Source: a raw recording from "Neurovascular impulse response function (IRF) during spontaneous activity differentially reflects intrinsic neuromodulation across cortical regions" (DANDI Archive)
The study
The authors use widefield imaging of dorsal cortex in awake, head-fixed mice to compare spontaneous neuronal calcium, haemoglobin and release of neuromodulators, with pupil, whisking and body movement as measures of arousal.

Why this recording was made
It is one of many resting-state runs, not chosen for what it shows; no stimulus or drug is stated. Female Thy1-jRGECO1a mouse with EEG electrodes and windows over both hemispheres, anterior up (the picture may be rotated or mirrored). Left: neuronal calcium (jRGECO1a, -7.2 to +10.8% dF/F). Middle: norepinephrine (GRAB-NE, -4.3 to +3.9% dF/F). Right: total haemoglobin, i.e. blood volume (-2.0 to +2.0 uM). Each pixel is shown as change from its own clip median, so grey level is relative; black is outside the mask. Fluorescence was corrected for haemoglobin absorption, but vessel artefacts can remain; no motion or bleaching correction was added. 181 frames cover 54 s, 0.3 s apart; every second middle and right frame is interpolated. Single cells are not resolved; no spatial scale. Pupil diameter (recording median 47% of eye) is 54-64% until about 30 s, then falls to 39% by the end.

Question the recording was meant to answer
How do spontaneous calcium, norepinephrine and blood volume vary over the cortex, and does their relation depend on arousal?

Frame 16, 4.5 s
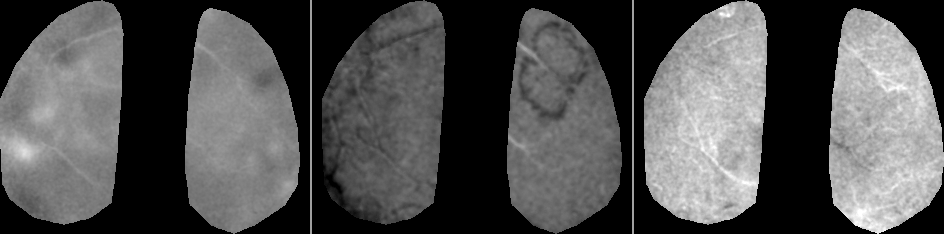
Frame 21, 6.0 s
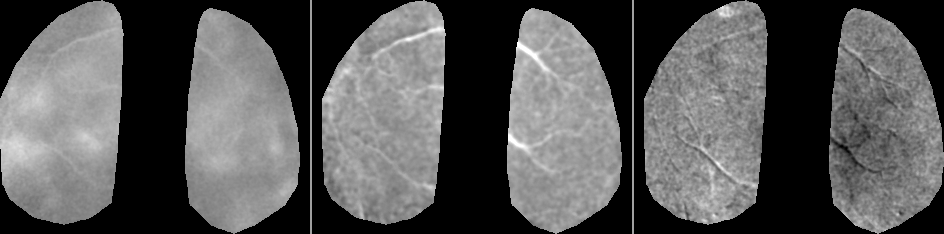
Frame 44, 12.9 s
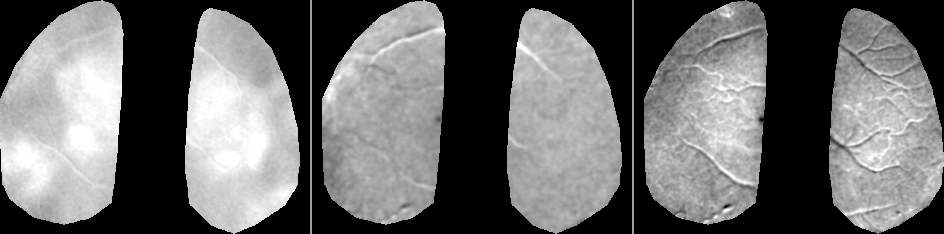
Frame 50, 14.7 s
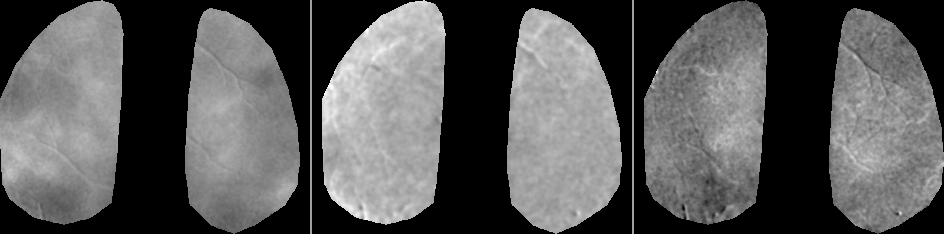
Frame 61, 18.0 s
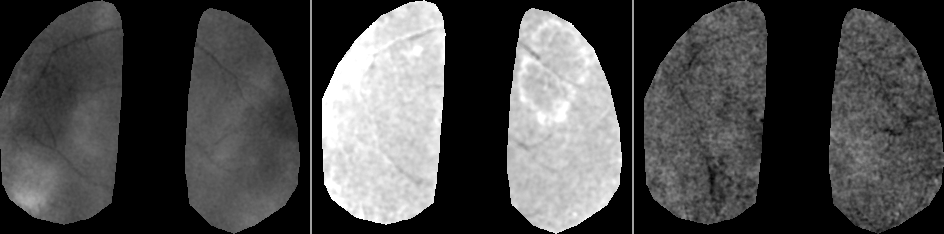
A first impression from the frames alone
One anterolateral module is a quiet hole during broad activity and a burst focus during quiet. Seen: a small round patch on the right is quieter than its active surroundings at 4.5, 10.8, 12.9, 22.8 and 54.0 s. At or next to nearly the same place a burst stands out from quiet cortex at 18.3, 29.1, 38.4, 44.7 and 46.2 s. A left partner is quiet at 4.5, 32.4 and 51.9 s and active at 16.8, 18.3 and 29.1 s. The notes treat these as separate bursts and deficits. Inference: they may be one paired module whose activity opposes that of medial-central cortex, through competing thalamocortical drive or inhibition. An orofacial or forelimb sensorimotor area is a guess, since no atlas is given.

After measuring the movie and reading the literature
One paired cortical patch bursts and goes dark
In two recordings of one awake resting mouse, a small patch at the front-side of the cortex and its rough mirror partner stand out at the same spot sometimes as bright bursts and sometimes as dark holes, but overall they rise and fall with the rest of the cortex and do not oppose it.

The first reader's main idea, a module that opposes medial cortex, failed its own test. Without removing the global signal, the patch and medial cortex rise and fall together at 4 of 4 patch-run pairs (r 0.44-0.78). Negative values appear after global removal, which partly forces them. A negative relation also remains at some sites once the immediate surround is regressed out, but not in the second run.

The state rule also fails. In this movie the right patch has no bursts in the most active quarter of frames, yet holes occur at every activity level. In a second run of the same mouse the pattern reverses: 14 bursts in the most active quarter and none in the quietest.

What is real is the place. At the right patch, 19 bursts and 39 holes share a centre to about two pixels. Using each site's own extreme frames, none of about 300 random sites is as tight. The site chosen in one half of the movie is recovered in the other. Its mirror partner moves with it (r=0.53, above all 294 other left sites). Sites carried over by vessel alignment are again among the most variable in the second run, with r=0.78 between sides. Similar pairs, picked for variance, occur in two other mice, but without an atlas they cannot be called the same area.

The simplest account is a paired domain with large local fluctuations on top of a shared cortical signal. Strict independence is not shown: fast activity is unrelated to medial cortex at one of four patch-run pairs only.

Could processing have made it? Median subtraction shifts the contrast and makes holes look commoner, but holes survive mean-referencing. Keeping every third frame may distort burst timing. Correction for haemoglobin is an unlikely source, as contrast hardly follows blood volume at zero lag. None of these would produce a paired site that returns in another run. The 54-s excerpts could well have produced the apparent state rule.

Seen: place, pairing, correlations. Untested: area, movement drive, inhibition. The record does not mention the patch and the paper was not found. The nearest opened paper, PMC10592480, reports paired functional regions and restless anterior lateral frontal cortex in the same mouse line. This is a small, sharply bounded example of that, and the frame-by-frame description is all that is left as new.

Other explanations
1) Opposition to medial-central cortex, the first reader's inference. Needed test: negative relation without global removal. Came out against: positive at 4 of 4. After global removal it is -0.38 to -0.53, partly forced by that step. For: right contrast vs medial -0.30, p<0.01; fast partial r given the surround -0.40 and -0.28 in the first run and -0.18 to -0.30 in two other mice, but 0.10 and 0.00 in the second run; left contrast -0.07, second run 0.07 and -0.02; medial dip at bursts p=0.07. Annulus regression can itself create negative values. Active opposition about 0.12. 
2) Small forelimb or mouth movements drive the bursts: fits pairing and sharp edges, untestable here; about 0.5, compatible with the main explanation. 
3) Vessel or haemoglobin-correction artefact: about 0.04. Contrast vs HbT at zero lag r=0.10-0.20, and HbT follows (0.36 at 0.6 s). A modest same-site relation to GRAB on the right (0.42; 0.29 in the second run) but not the left (0.04, 0.02) leaves some channel cross-talk possible. 
4) Median subtraction or display: shifts the zero of the contrast and so makes holes look commoner; holes remain after mean-referencing, and it cannot move or pair a site. 
5) Aliasing from keeping every third 10-Hz frame: can distort the speed and length of bursts and the fast statistics, not the place.

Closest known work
Nearest: PMC10592480 (opened), Thy1-jRGECO1a widefield, awake mice. Same: bilaterally symmetric functional regions including forepaw and mouth; anterior lateral frontal cortex varies strongly at rest, less in locomotion, and is more bilaterally symmetric at rest. Differs: regional averages over five mice; the passages read do not follow one small domain as both hole and burst. PMC11209646 (opened): voltage follows pupil most in medial sensory-motor cortex and slightly negatively in lateral motor cortex; averages. PMC7758730 (opened): 3-6 Hz power falls with task engagement, most in somatomotor cortex. PMC5883328 (opened): locomotion depolarises limb cortex and hyperpolarises barrel cortex, a true opposite sign not found here. PMC6510533 (opened): ongoing activity is bilateral, strongly in S1. Left as new: only the frame-by-frame description of one small paired site.

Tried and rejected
Opposition: positive raw relation at 4 of 4 patch-run pairs. Hole-in-activity, burst-in-quiet: holes at all levels in the first run, pattern reversed in the second. Lower burstiness in broad activity: 2 of 2 patches in the first run, 0 of 2 in the second. Mean contrast at high vs low pupil: -0.59 vs -0.52, no difference. Medial dip at bursts: p=0.07. In the second run the left site choice moved between halves, (48,47) then (57,62), and in the other mice some peaks also moved. One HbT test failed on array size and was rerun. My first draft called the fast activity independent of medial cortex and both sites the most variable of their hemisphere; both were too wide and are withdrawn.

